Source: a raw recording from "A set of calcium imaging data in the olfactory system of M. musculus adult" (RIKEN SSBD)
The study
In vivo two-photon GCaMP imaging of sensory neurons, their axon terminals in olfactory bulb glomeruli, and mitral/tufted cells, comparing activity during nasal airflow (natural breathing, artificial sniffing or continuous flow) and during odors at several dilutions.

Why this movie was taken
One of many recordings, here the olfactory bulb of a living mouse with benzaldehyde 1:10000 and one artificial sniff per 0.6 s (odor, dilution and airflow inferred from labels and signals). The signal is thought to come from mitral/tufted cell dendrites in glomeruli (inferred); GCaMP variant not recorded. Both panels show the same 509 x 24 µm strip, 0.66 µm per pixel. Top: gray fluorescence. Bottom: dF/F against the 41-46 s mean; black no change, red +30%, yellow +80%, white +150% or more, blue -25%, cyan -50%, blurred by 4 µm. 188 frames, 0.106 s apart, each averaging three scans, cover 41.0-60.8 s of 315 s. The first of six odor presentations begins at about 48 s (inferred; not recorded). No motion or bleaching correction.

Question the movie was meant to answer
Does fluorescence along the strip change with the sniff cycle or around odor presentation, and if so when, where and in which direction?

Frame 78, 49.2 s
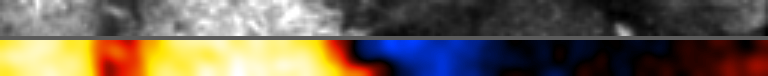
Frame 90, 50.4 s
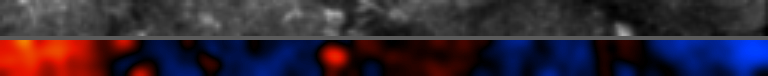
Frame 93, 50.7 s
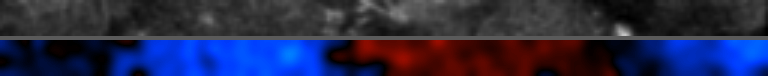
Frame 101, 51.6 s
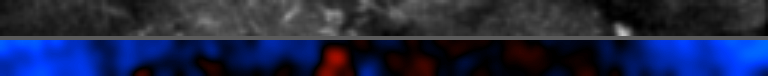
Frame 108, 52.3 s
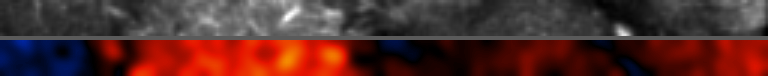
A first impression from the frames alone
An edge cell skips the first odor wave, joins the second, then brightens alone before the neighboring glomerulus rebounds. Seen: at 49.2 and 49.5 s the stretch is strongly raised but its edge, where this body lies, shows no bright body. By 49.8 to 50.0 s the body is among the brightest points on the strip. It outlasts the tuft at 50.4 to 50.5 s, nearly fades by 50.7 to 51.2 s, then brightens again from 51.3 s while the tuft is still below its mean. The whole stretch becomes raised only at about 51.7 s. Inference: its timing differs from the tuft's at both recruitment and rebound, so slow clearance alone cannot explain it. It could be an external tufted cell that restarts the glomerulus, or a juxtaglomerular interneuron active while the tuft is suppressed. The first would be a source of the rebound, the second a source of the undershoot. The cell type is unknown, and the gray image may contain two adjacent bodies.

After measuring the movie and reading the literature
One edge body responds only from second wave
In one mouse's smell centre, one cell-sized body at the edge of an odor-responding unit shows no measurable response of its own to the first odor wave but a strong one to the second, less than a second later, in both recordings examined; it does not reliably lead the unit's later recovery.

What was not testable comes first: the cell's type, its depth, any causal role, and the other five presentations of each recording. The claim rests on one body in two events.

The left-middle stretch behaves as one odor-responsive glomerulus. It answers two odor waves about equally, dips to about half its resting level, then recovers with the sniff rhythm. On its right edge is a compact body about 14 µm wide.

The central observation holds in 2 of 2 movies. In the first wave the body's place is a gradient from bright tuft to dark border without a local peak; in the second it is among the brightest points. Its second/first ratio is 2.55 and 2.76, against 0.89 and 0.98 in the tuft. None of 299 and 687 other windows of similar first-wave amplitude reaches it. At the same tuft brightness the body is about 1.8 times brighter after the second wave, and its contrast against its flanks, with no fitted scaling, is near or below baseline in wave 1 and more than 23 SD above it in wave 2. A bar next to it joins the first wave fully, so the edge is not simply blind to that wave. A hidden response up to a quarter of the second remains possible.

Against motion, the sharpest landmark is unchanged between waves. Two other structures do change in the periodic movie but hardly in the sister, so an axial shift is unlikely, not excluded. Averaging, clipping and smoothing treat both waves alike, and clipping works against the effect.

The second half is weaker. The body outlasts the tuft, fades and brightens again while the tuft is below its mean. But both turn upward from the same frame in 2 of 2 movies. The body is ahead at 25% recovery in one movie only, and level at 50% in both. 'Brightens alone' is partly a matter of its higher starting level. That it restarts the glomerulus is not supported; that it causes the undershoot is untested.

I infer a soma recruited by the second of two close inputs, tufted-type slightly more likely than an interneuron. Published work already shows timing diversity among sister tufted cells (PMC6597857), whole-glomerulus facilitation over inhalations (PMC8059884) and late glomerular-layer responders (PMC4219419). What is left is one edge body that ignores a first wave its neighboring tuft answers fully: a new case of a known kind. The source paper could not be read. The remaining presentations in the original files would decide whether it is reliable.

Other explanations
1. Spill from the tuft only: rejected. At equal tuft brightness the body is about 1.8 times brighter after wave 2, and 0 of 299 and 0 of 687 comparable windows match it. Under 3%.
2. Slow clearance alone: explains the afterglow at 50.4-50.7 s; not the missing first wave nor the renewed rise. Under 5%.
3. Axial shift bringing a body into plane: about 6%. Against: sharp landmark unchanged between waves (shift at most 0.1 native pixel, correlation 0.99; +17/+20% and +22/+20%), adjacent bar unchanged, event repeats in the sister. For: two right-side structures change between waves in the periodic movie; not in the sister.
4. Juxtaglomerular interneuron active while the tuft falls: compatible in timing, about 30%; needs GCaMP outside M/T cells. Causing the undershoot is untested.
5. Body starts the rebound: about 6%. A lead of about 0.3 s at 25% recovery in 1 of 2 movies, none in the other; same trough frame in 2 of 2.
6. Small first-wave response below detection: not excluded, up to about a quarter of the second. 'Skips' should read 'at least about four times weaker'.
7. Uneven odor in the two waves, the second stronger at the nose: not excluded as a trigger, but the tuft answers both about equally, so it would need a threshold in this body.

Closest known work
Nearest: PMC6597857 (opened). Same: sister superficial tufted cells of one glomerulus differ in inhalation-linked timing (onset SD 45 ms vs 19 ms for PG cells). Differs: inhalations 4 s apart, averaged, so first-versus-second recruitment is not resolved.
PMC8059884 (opened). Same: responses facilitate, adapt or are suppressed over successive inhalations; facilitation ascribed in discussion to entrained ET cells. Differs: whole tufts; here the tuft does not facilitate and one edge body does.
PMC4219419 (opened). Same: late or slow responders among glomerular interneurons and mitral cells. Differs: seconds-scale; tufted cells fast and adapting.
PMC3578271 (opened). Same: juxtaglomerular shell with ON, OFF and INHIBITED cells. Differs: no second-wave-only cell in the passages read.
PMC6397951 (opened). Juxtaglomerular cells of one glomerulus begin within tens of ms; this body is a whole wave late.
PMC5890244 (opened). Temporally diverse sister M/T cells; first sniff only.
PMC6397952 (opened). M/T spikes depend on the previous sniff's concentration.
PMC6620393 (opened). Vasopressin tufted cells inhibited by nerve stimulation in slices; a candidate type only.
Left as new: one edge body not measurably recruited by a first odor wave to which its neighboring tuft responds fully. Only passages around search words were read, so absence in print is not proven.

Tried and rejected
Regression on pre-odor sniffs: usable in the periodic movie (r 0.82), not in the sister (r 0.19). Wave-1 scaling forces the mean wave-1 residual to zero by construction, so its 25-42 SD is not independent evidence of absence; the unscaled local contrast, matched-brightness and window-null tests were added. Slope sweep: slopes of 0.55 and above push wave 1 negative, slope 0.2 leaves up to a quarter of wave 2. Deconvolution: descriptive only. Lead at the rebound: not upheld in the sister. Earlier suggestion of a second second-wave-preferring structure on the opposite edge: withdrawn as evidence for a class, since its ratios are at the edge of the ordinary border range. Ring shape or nuclear exclusion: unresolved at 2 µm. Processing: three-scan averaging, light smoothing, gamma, contrast clipping, offset and a 20 s excerpt apply equally to both waves; clipping (16-17% of body display pixels in wave 2, none in wave 1) lowers the measured ratio; smoothing adds tuft light in both waves. Averaging hides any lead shorter than about 0.1 s. A check failed on an import.

